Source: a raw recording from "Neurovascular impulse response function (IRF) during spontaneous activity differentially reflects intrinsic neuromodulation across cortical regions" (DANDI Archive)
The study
The authors use widefield imaging through windows over both hemispheres of awake, head-fixed mice to ask whether the coupling between spontaneous neuronal activity and haemodynamics depends on neuromodulation. Pupil, whisking and body movement track arousal.

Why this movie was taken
It is one of many resting-state recordings, not chosen for what it shows, and may be uneventful. Female Thy1-jRGECO1a mouse with a GRAB-ACh sensor; no stimulus. Three panels show the same dorsal cortex, nominally anterior up (possibly rotated or mirrored): left, population neuronal calcium (jRGECO1a); middle, acetylcholine (GRAB-ACh); right, total haemoglobin (blood volume; dilating vessels brighten). Brighter is above each pixel's clip median; black is outside the exposed cortex. Ranges: calcium -4.7 to +11.5% dF/F, GRAB -3.4 to +7.5% dF/F, haemoglobin -3.1 to +3.6 uM. 181 frames, 0.3 s apart, 0-54 s of a 10 Hz recording; every second middle and right frame is interpolated. Smoothed; fluorescence corrected for haemoglobin absorption, but vessel artefacts can remain; no motion or bleaching correction by the clip makers. Single cells are not resolved; spatial scale unknown. Recorded behaviour: whisking is higher at about 34-48 s; pupil is 21-25% until 42 s, peaks at 38% in 46-48 s, then falls to 28%.

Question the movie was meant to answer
How do calcium, acetylcholine and blood volume vary over time and across cortex at rest, and how do they relate to each other and to arousal?

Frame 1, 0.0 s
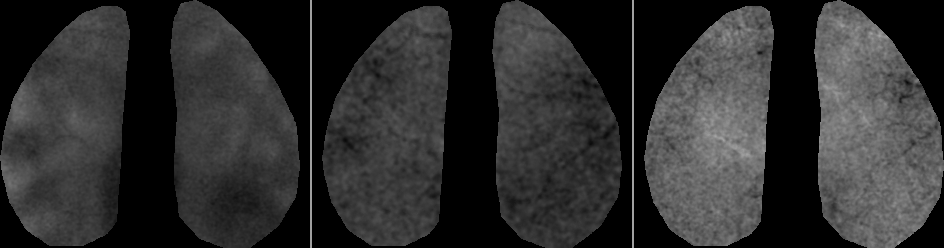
Excitatory neurons, mostly pyramidal cells, carry jRGECO1a across both hemispheres of this dorsal cortex, so the calcium signal sums the spiking and neuropil activity of many cells. Cholinergic axons, chiefly from the basal forebrain, release the acetylcholine that GRAB-ACh reports. Pial arteries and the arterioles diving from them set local blood volume, read as total haemoglobin. In other work, active neurons and astrocytes relax arteriolar smooth muscle, so blood volume follows calcium by about a second, while arousal raises acetylcholine and noradrenaline, which can change cortical firing and act on vessels. The experiment asks whether that coupling holds constant or shifts with neuromodulatory state.

The mouse is starting in a low-arousal state, with the recorded pupil small. Population calcium sits near or a little below its median but is uneven: lateral patches of the left hemisphere are modestly active beside a quieter zone, and the posterior right cortex is below its median. Acetylcholine is slightly low across both hemispheres, which fits quiet rest. Blood volume is slightly below its median on average, with left central tissue and a thin vessel running to the midline of the left hemisphere standing out above it. One frame cannot tell an artery from a vein, though a course to the midline would suit a vein draining to the sagittal sinus. The local excess may reflect earlier activity, which one frame cannot show.

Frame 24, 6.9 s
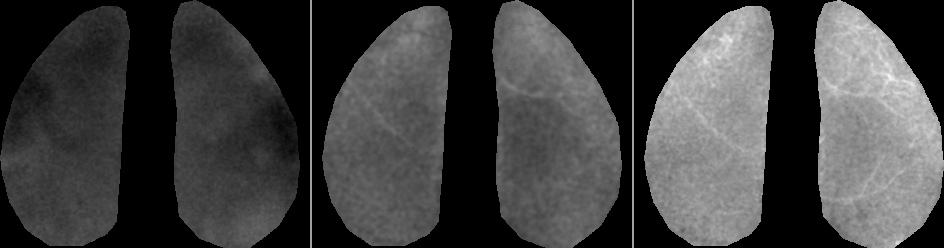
Cortical networks are producing brief, shifting bouts of population activity while the mouse remains in its small-pupil state. Patches of excitatory-neuron calcium turn over within about a second, often with rough mirror symmetry: lateral cortex is active on both sides at 1.5 s and, more strongly, at 3.0-3.3 s around quiet central zones. Between these, at 1.8 s, medial and central cortex fires broadly on both sides. Callosal links or shared thalamic drive probably coordinate them. Near 5.1-5.7 s lateral and anterolateral cortex activates bilaterally, then falls below its median by 6.9 s.

Blood volume drops abruptly with the 1.8 s burst, to about 1.3 uM below median, most along both medial margins and the left midline vessel, and largely recovers by 2.4 s. A neurovascular response would be delayed and positive, so a pressure change or small movement acting on veins is more likely. Blood volume is now raised across both hemispheres, most clearly anteriorly and along branching pial vessels. This follows the 5.1-5.7 s bout by about a second, as neurovascular coupling predicts, but its wider spread also fits a global vasomotor or arousal influence.

GRAB-ACh is low until 2.4 s, higher by 3.6 s, dips near 5.4 s and recovers now. These swings suggest fluctuating cholinergic tone without large pupil dilation, although the vessel-shaped signal indicates some residual haemoglobin artefact.

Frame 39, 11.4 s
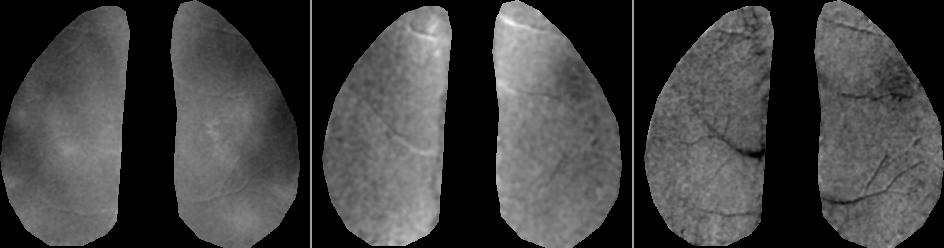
The cortex fires in bilateral central bursts just as GRAB-ACh jumps and pial vessels lose blood volume, though the recorded pupil stays small. GRAB-ACh rises briefly at 9.6 s, falls back by 10.2 s, then rises more strongly by 11.4 s, both times most in anterior and medial cortex of both hemispheres. Bursts of basal forebrain firing could do this, but so brief a swing leaves room for artefact.

Excitatory neurons first fire in patches: bilaterally in lateral cortex at 7.8 s, in the right central core at 8.1 s, then at 9.0 s in a left lateral focus and anteromedially on both sides. Medial and central cortex then fires on both sides at 9.6 and 11.4 s, in step with the two GRAB-ACh rises, while lateral zones stay quiet.

Blood volume falls from its peak near 7 s by 7.8 s, partly recovers near 9-10 s without clearly matching the 9.0 s focus, then drops again at 11.4 s together with the burst. Vessels that gained blood at 6.9 s, including the left midline one, now show a loss. Constriction, whether from reduced drive or noradrenaline, would have to be unusually fast, and paired light-dark edges in both hemispheres suggest slight brain motion. The low-acetylcholine right anterolateral patch overlaps a low-blood patch, so it may be a correction artefact.

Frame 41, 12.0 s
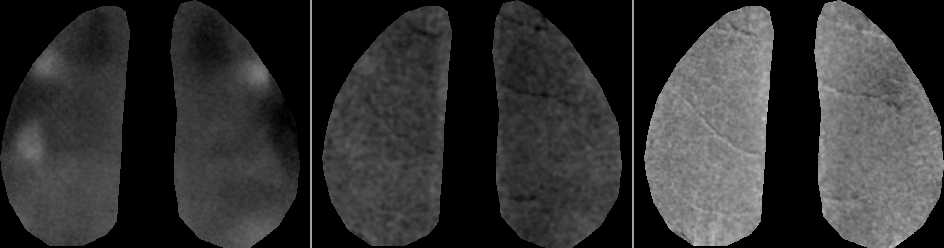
Excitatory networks switch from broad, moderate activity to a few synchronous hotspots. Calcium falls across both hemispheres by 11.7 s. By 12.0 s, paired anterolateral foci fire together while anterior zones drop below their median on both sides, perhaps through callosal or shared thalamic drive, with inhibition or reduced input around them. A left lateral focus is active while its right counterpart, faintly raised at 11.7 s, has gone quiet, so symmetry is only partial.

GRAB-ACh falls everywhere as blood volume rises almost uniformly, and vessels reverse contrast oppositely in the two signals. Arteries may be redilating, but this rise does not match the new foci and is too early to be their haemodynamic response. Anteromedial GRAB-ACh loses more than 4% dF/F in a single 0.6 s step. Such a fast mirror-image swing suggests residual haemoglobin correction or motion error, so at most part of the 11.4 s rise was acetylcholine.

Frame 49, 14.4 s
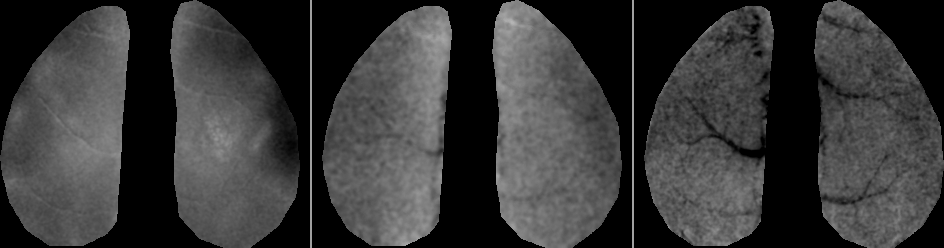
Excitatory networks pass quickly through several states as blood leaves the pial vessels. The foci spread at 12.3 s, when right lateral cortex joins and restores bilateral symmetry. Central cortex fires on both sides at 12.6 s, and activity is broad and strongest posteromedially by 12.9 s, then collapses by 13.2 s. Lateral zones fall silent on both sides at 14.1 s, and diffuse medial and central activity returns at 14.4 s.

Blood volume falls across cortex instead of rising after the foci, partly recovers by 13.8 s, then drops steeply by 14.4 s, most in branching vessels and along both medial margins. This deepest loss coincides with the return of central activity, so delayed local drive is not dominating here. Sympathetic or noradrenergic constriction, or a pressure change from movement, might contribute. Motion alone is less likely at 14.4 s, because vessels show solid loss rather than paired edges. The left vessel widens at the midline, as a vein draining to the sagittal sinus would.

GRAB-ACh rises in two steps, at 12.6 s and more strongly at 14.4 s, strongest medially, each time with broad central calcium and falling blood. Some acetylcholine release is plausible, but opposing blood volume makes haemoglobin correction error a rival explanation.

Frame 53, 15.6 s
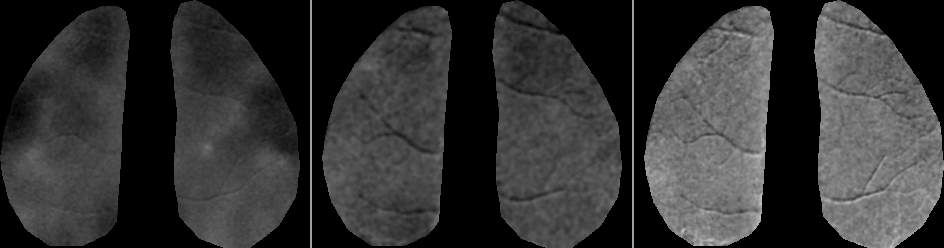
The cortex refills with blood within one 0.6 s measurement step. Both hemispheres go from a vessel-centred deficit at 14.4 s back to about their median by 15.0 s, with posteromedial cortex slightly above it, and stay there. This refill is nearly uniform and coincides with shifting calcium foci rather than trailing them, so it is unlikely to be their local haemodynamic response. So quick a reversal weakens my earlier suggestion of sympathetic or noradrenergic constriction; a brief pressure or movement effect on pial veins fits better, and recorded body movement is somewhat raised at 14-16 s. By 15.6 s the vessels carry paired edges in both hemispheres, which suggests the brain has shifted slightly.

Excitatory networks keep reorganising: posterolateral patches activate on both sides at 14.7 s with a left central focus, and a right central focus stands out at 15.0 s. By 15.6 s anterior and lateral zones are quiet bilaterally, probably through shared loss of drive.

GRAB-ACh drops as blood rises, again in mirror image with dark vessels, so I would not read this as a fall in acetylcholine alone.

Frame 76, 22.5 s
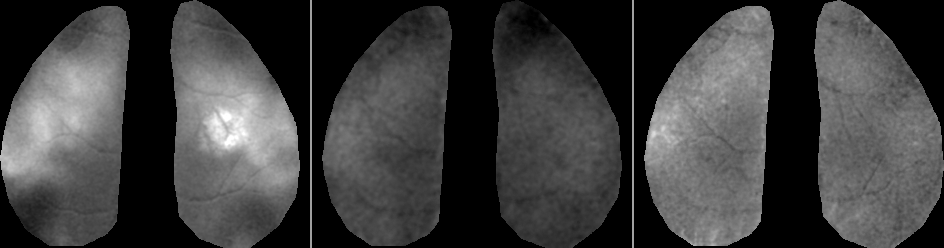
Excitatory neurons in right central cortex, probably somatosensory, are firing the strongest synchronous burst so far, while wide central and lateral areas of both hemispheres activate and posterolateral zones stay quieter. Central cortex swings repeatedly: a mirror-paired trough at 19.2 s gives way to bilateral central activity at 19.8 s, and at 21.9 s anterior and anterolateral cortex falls well below its median on both sides before recruiting into this burst 0.6 s later. These circuits may be alternating between down-like and up-like states. The intense core lacks an equal left counterpart; lateralised sensory input from a small movement is possible. The recorded pupil stays small, so the burst does not require a large arousal change.

Blood volume falls by 16.8 s, recovers by 18.0 s, dips again with the 19.8 s activity and keeps fluctuating. It is now highest in left lateral cortex, where calcium peaked at 21.0 s and most strongly at 21.6 s: a better match to local neurovascular coupling. Blood has not yet risen under the right burst, as a vascular delay predicts.

GRAB-ACh falls with blood volume at 16.8 s, breaking the mirror image, so correction error alone need not explain every swing. It then recovers modestly, but shows no matching focus.

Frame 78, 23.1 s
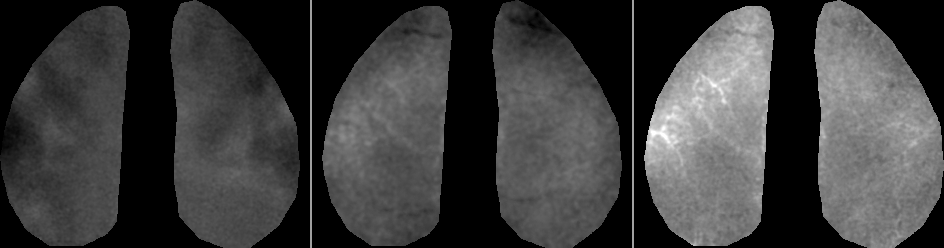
Excitatory networks drop out of the burst almost together, probably entering a shared down-like state. By 22.8 s broad activity has weakened, the right core has shrunk, and a weaker left central focus stands out as its rough mirror partner, so the burst was less one-sided than I said. By 23.1 s jRGECO1a is near its median over most cortex and below it laterally on both sides. Such a fast bilateral fall suggests an abrupt loss of shared drive or recruited inhibition.

Blood volume moves the other way. Fine branching vessels in left lateral and central cortex, probably dilating arterioles, fill strongly, with weaker filling in right lateral cortex. This fits a delayed response to the left activity of the past few seconds, although interpolation blurs the exact lag. The right core still shows no matching rise.

GRAB-ACh rises only slightly and remains low in right anterior cortex. Its left branches brighten alongside blood volume, so haemoglobin overcorrection may explain them better than local acetylcholine release.

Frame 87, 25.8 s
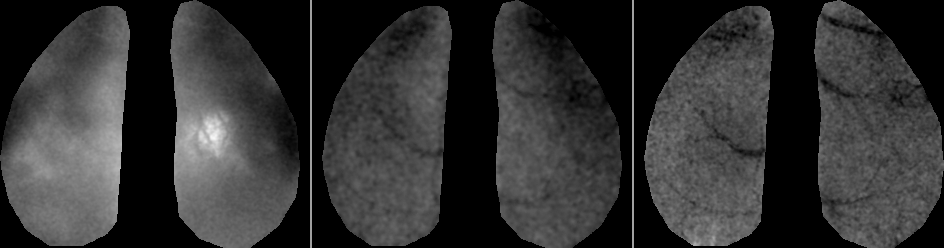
Excitatory networks rebound from a quiet state into another synchronous burst while the blood-volume rise drains away. By 25.2 s calcium forms paired central troughs, with anterolateral and posterior cortex active on both sides. At 25.8 s the right trough becomes an intense core, where the 22.5 s burst sat, amid broad medial and posterior activity. This second trough-to-burst swing supports down-to-up switching in a locally excitable circuit; the left again lacks an equal core.

Blood volume peaks in left lateral branches near 23.4 s, while the midline vessel fills most at 24.0 s, supporting arterioles upstream and a draining vein. Everything then falls, until vessels are below their median at 25.8 s. This could be the delayed result of the 23.1 s calcium drop; the right core never gained a clear matching rise, and the new burst is too recent to have one.

GRAB-ACh rises and falls with blood, vessels included, so haemoglobin overcorrection probably contributes. It gives no sign that the burst needs an acetylcholine surge.

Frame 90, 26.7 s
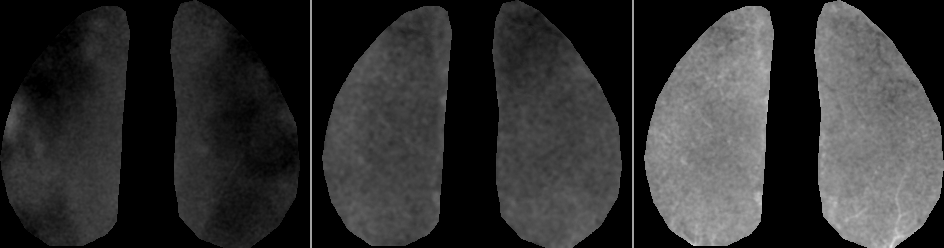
Excitatory networks have switched out of the burst, and wide lateral cortex has fallen into a shared down-like state. jRGECO1a drops from the intense right core to just below its median by 26.1 s. That is faster than the roughly 0.39 s half-decay measured for this indicator in cortical cells (PMC4846379), so firing probably stopped abruptly, and correction or motion error may sharpen the fall. A left posterolateral patch at 26.1 s and a right lateral-edge patch at 26.4 s are active only briefly. By 26.7 s calcium is below its median laterally on both sides, leaving a small left lateral-edge focus. Shared loss of drive or recruited inhibition could do this.

Blood volume climbs almost uniformly within about 0.6 s, as it did at 15.0 s, without a peak under the spent core. The timing could suit a fast response to broad activity, but the uniformity fits global vasomotion or pressure better, and recorded body movement is somewhat raised at 26-28 s. Paired vessel edges at 26.4 s also suggest slight brain motion.

GRAB-ACh changes little overall as blood rises, so haemoglobin overcorrection cannot be a fixed rule, and no cholinergic surge accompanies the collapse.

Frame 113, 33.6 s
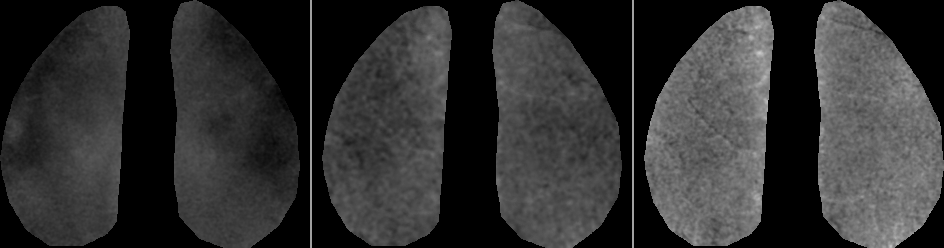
Excitatory networks keep alternating between broad activation and partial silence, and the leading central site changes sides within a second. By 29.1 s both hemispheres are broadly active with paired anterolateral foci, and the strongest central core is on the left; at 29.7 s the right core fires the strongest burst of this stretch, with broad activity around it. Both central circuits can therefore lead, so I would weaken the idea of lateralised sensory input to the right. Activity then collapses, and at 30.9 s the cortex reaches its deepest silence so far, most completely on the left, while small right central and lateral spots persist. At 31.2 s medial and posterior cortex and the right core fire again with anterolateral cortex silent; by 32.4-33.0 s activity is lateral, and by 33.6 s lateral zones are quiet.

Blood volume is reduced at 29.1 s, most in the right hemisphere, then rises above its median on both sides by 30.6 s, about 0.9 s after the 29.7 s burst, and is spent by 31.8 s. That delay fits a response to the burst, but the rise lacks its focus.

GRAB-ACh is low at 29.1 and 31.2 s, especially in right anterior cortex, which has recovered by 33.6 s. Swings this large have recurred throughout rest, so this alone is not clear evidence of release before whisking increases.

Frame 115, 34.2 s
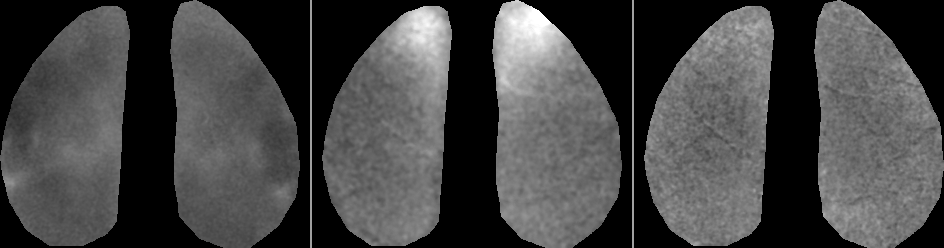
Cholinergic axons are probably releasing acetylcholine in frontal cortex as the recorded whisking increases. Within one 0.6 s measurement step, GRAB-ACh surges by about 4-5% dF/F in anteromedial cortex of both hemispheres, likely including secondary motor cortex, and by about 2% across the hemispheres as a whole. This is the most convincing cholinergic event so far: blood volume barely changes, with no matching frontal focus, so haemoglobin correction cannot easily explain the frontal core, though it may contribute to the bright right vessel. A movement-related optical change remains possible. In other work, cortical acetylcholine rises with facial movement and leads pupil dilation (PMC13251989), and cholinergic axons across dorsal cortex track whisking bouts (PMC10238096); here the pupil is still small, so release may be tied to movement before strong pupil-linked arousal.

Excitatory neurons dip at 33.9 s, with right posterior cortex quietest, then recruit broadly by 34.2 s. Small paired posterolateral foci appear, possibly from whisker feedback. Calcium has no frontal peak, so local firing does not simply mirror acetylcholine. Interpolation hides which signal led, and any blood response to this activation has yet to appear.

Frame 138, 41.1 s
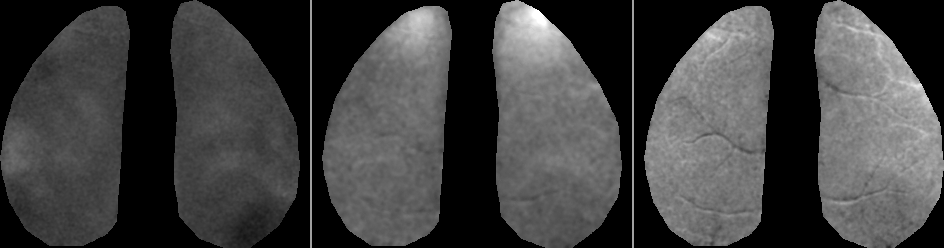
The cortex moves into a quieter, less bursty state as whisking continues, while frontal acetylcholine stays above the rest of cortex. Excitatory neurons fire central bursts at 34.8 and 35.4 s, strongest in the right core with a weaker left partner, and a last small bilateral one at 37.5 s. Otherwise calcium stays close to its median, and the frame-to-frame swings of each hemisphere shrink from about 1% at rest to 0.4% dF/F. Right posterior cortex, probably visual, drops lowest near 37-39 s. In other mice, movement and whisking also damp resting cortical fluctuations (PMC10592480); cholinergic desynchronisation could be the cause here, but is not proven.

GRAB-ACh remains highest in anteromedial cortex but is not steady: it falls by more than half by 38.4-39.0 s, with partial rebounds at 37.2 and 40.2 s, while posterior cortex returns to its median. This suggests waning, pulsed release. The frontal patch gains a bright edge along an anterior vessel at 36.0 and 40.2 s, so movement or haemoglobin error adds to it. The recorded pupil is still small.

Blood volume is slightly low at 36.6 s, then tissue gains a little while midline vessels, probably veins, stay depleted until about 39 s. After a dip at 39.0 s it rises modestly to 41.1 s, including right anterolateral branches, despite low calcium. A delayed response to the bursts may contribute early, but the later rise suggests arousal-related or systemic vascular drive. Paired vessel edges at 41.1 s indicate some brain motion.

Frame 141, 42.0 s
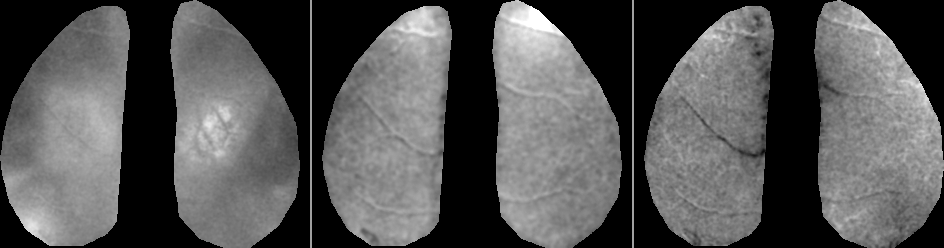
Excitatory networks break out of the quiet state into strong bilateral activity while whisking and frontal GRAB-ACh remain high. jRGECO1a stays near its median through 41.7 s. By 42.0 s both hemispheres are 3-4% above it: the right central core fires intensely, left central cortex activates more broadly and a left posterolateral focus appears, while lateral zones on both sides stay quieter. Raised acetylcholine therefore does not prevent such activity, so desynchronisation cannot be the whole story. The change comes just as the recorded pupil begins to leave its small range and body movement reaches its highest recorded level (42-44 s), so movement and arousal are likely drivers.

Blood leaves the left midline vessel, probably a vein, and the medial margins by 42.0 s, too early to be a response to the burst. Changing vessel edges suggest that movement or pressure displaced the brain.

GRAB-ACh rises across the whole cortex between 41.1 and 42.0 s, posterior regions included, while mean blood volume hardly changes, so a second, wider release of acetylcholine is plausible. The frontal patch again has a sharp border along an anterior vessel, and other vessels brighten. Diffusing transmitter would rarely stop so abruptly, so movement or haemoglobin error shapes the frontal pattern, though some sustained release remains plausible.

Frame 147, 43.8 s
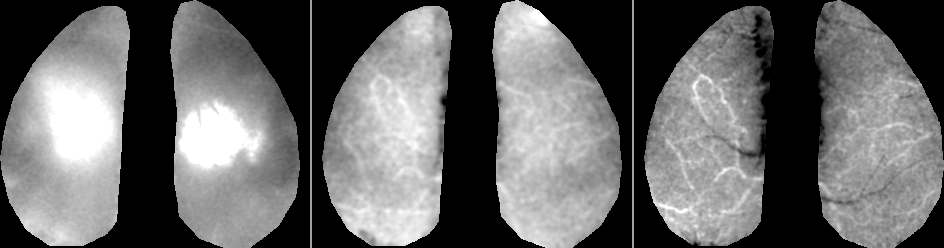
Excitatory networks hold both central cortices in a strong, sustained activation as the recorded pupil dilates and body movement stays high. Calcium has not returned to its median since 42.0 s. The right core spreads at 42.3 s with a small left partner, then dims to about half by 42.9 s while both hemispheres stay about 3% above median. At 43.5 s several left patches ignite beside the right core, and by 43.8 s they merge into an intense left field about twice the area of the right; both exceed the display range, so their true peaks are unknown. This corrects my view that the left lacks an equal core. In other mice, locomotion strongly activates forepaw and hindpaw somatosensory areas (PMC10592480), so limb movement is a likely cause here, with callosal recruitment possible.

Branching vessels, probably arterioles, fill across both hemispheres by 43.2 s while midline vessels stay depleted, then wane slightly on the right by 43.8 s. Right core tissue gains more than its surroundings at 43.2 s, about a second after its 42.3 s peak, as local coupling predicts, though the wide vessel filling suggests arousal or movement too.

GRAB-ACh loses its sharp frontal border and climbs to 4-5% in both hemispheres, as high posteriorly as frontally, while mean blood volume is steady, so wider acetylcholine release is plausible. The arterial loop indicates haemoglobin error, and extra brightness over both active cores, in step with calcium, could be local release or leakage between signals.

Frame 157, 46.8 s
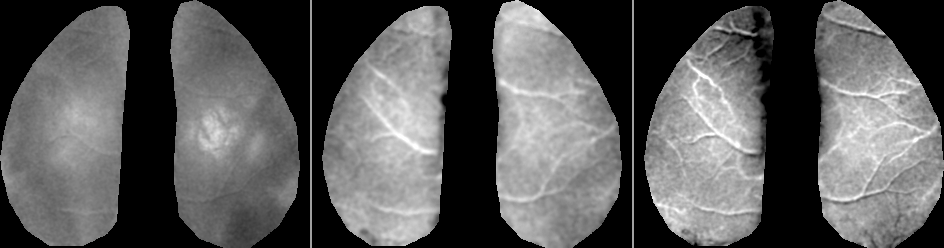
Blood surges through both central cortices in the delayed, local way neurovascular coupling predicts. The intense left calcium field shrinks to about half its area by 44.7 s, though the hemisphere stays several percent above median. Tissue and branching arterioles above it fill to a peak at 45.0 s, about 1.2 s after the calcium peak. Blood over the right core peaks then too, and at 45.6-46.2 s it stands about 1.2 uM above surrounding cortex, so coupling is present on both sides, with a broader surge on the left. The left midline vessel, depleted through 44.4 s, brightens from about 45.6 s, and a posterior right vessel is full by 46.8 s. That arteriole-before-vein order suggests blood draining downstream, although a pressure change as movement settles could also refill veins. Medial frontal tissue on the left stays depleted.

Excitatory neurons in the right core fire near the display ceiling until 46.2 s, with a smaller left partner re-brightening at 46.2 s. Both weaken by 46.8 s, as the pupil nears its peak, but remain well above median.

GRAB-ACh peaks across the whole cortex at 45.0 s, before the recorded pupil maximum, and eases by 46.8 s. In other mice cortical acetylcholine also leads the pupil (PMC13251989). But the peak coincides with the blood peak and brightens along the same vessels, even switching toward veins, so haemoglobin error inflates it and shapes its pattern.

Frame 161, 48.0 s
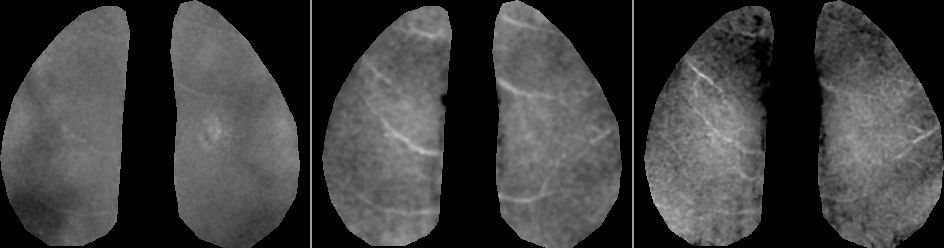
Excitatory networks fire another bilateral burst near the pupil peak, then quieten as the recorded whisking ends. By 47.1 s the right central core, weaker at 46.8 s, flares again with a smaller left partner and a left posterolateral patch, probably visual cortex. The burst shrinks by 47.4 s and is mostly gone by 47.7 s, when calcium in both hemispheres drops to about 2% above median, close to ending the activation that began at 42.0 s. At 48.0 s that left posterolateral patch has swung below its median while a faint right core persists, so the local circuits do not switch off uniformly.

Blood drains from branching vessels and anterior cortex on both sides, and both hemispheres fall below their median. Tissue over the two central cores still holds about 0.8-1.1 uM more than its surroundings, so the local response to the sustained activation outlasts the global drainage, although no new peak follows the 47.1 s burst.

GRAB-ACh falls across the tissue, frontal cortex included, from about 3.5% to 1.2% in 0.9 s, which fits waning cholinergic release as whisking ends. Blood falls too, so correction error may contribute, yet several vessels stay bright in GRAB-ACh as their blood signal fades, so the two signals do not simply track each other.

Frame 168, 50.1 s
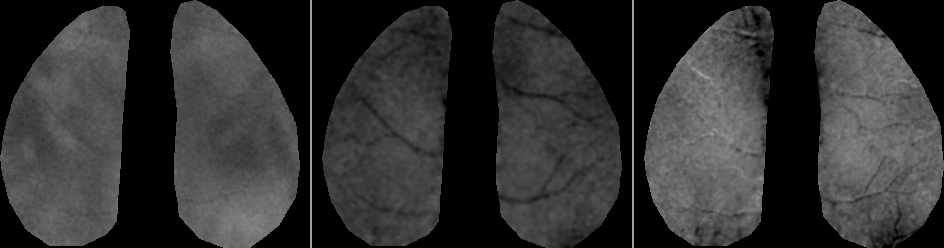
Excitatory networks fire another bilateral burst as the recorded whisking ends. At 48.3 s the right central core reignites intensely with a broader, weaker left partner and a right posterolateral patch. Nearly all of it is gone by 48.6 s, again suggesting abrupt loss of drive or recruited inhibition. Only smaller events follow: a right lateral focus at 49.5 s beside a silent zone, then mild right posterior activity by 50.1 s as right central cortex dips.

GRAB-ACh falls throughout both hemispheres, which fits cholinergic release waning as whisking stops and the recorded pupil shrinks. The first part of the fall, to 48.6 s, runs alongside falling blood, but GRAB-ACh keeps sinking to below its median by 50.1 s while blood partly recovers, so haemoglobin correction is unlikely to explain it all, although vessels reversing from bright to dark show that error persists.

Blood reaches its low at 48.6 s, then partly refills tissue by 49.2 s, while anteromedial cortex stays below its median, clearly so on the left. The roughly one-second delay suits a response to the burst, but the earlier excess over the cores only keeps shrinking, without a new peak, so global vascular recovery is equally plausible.

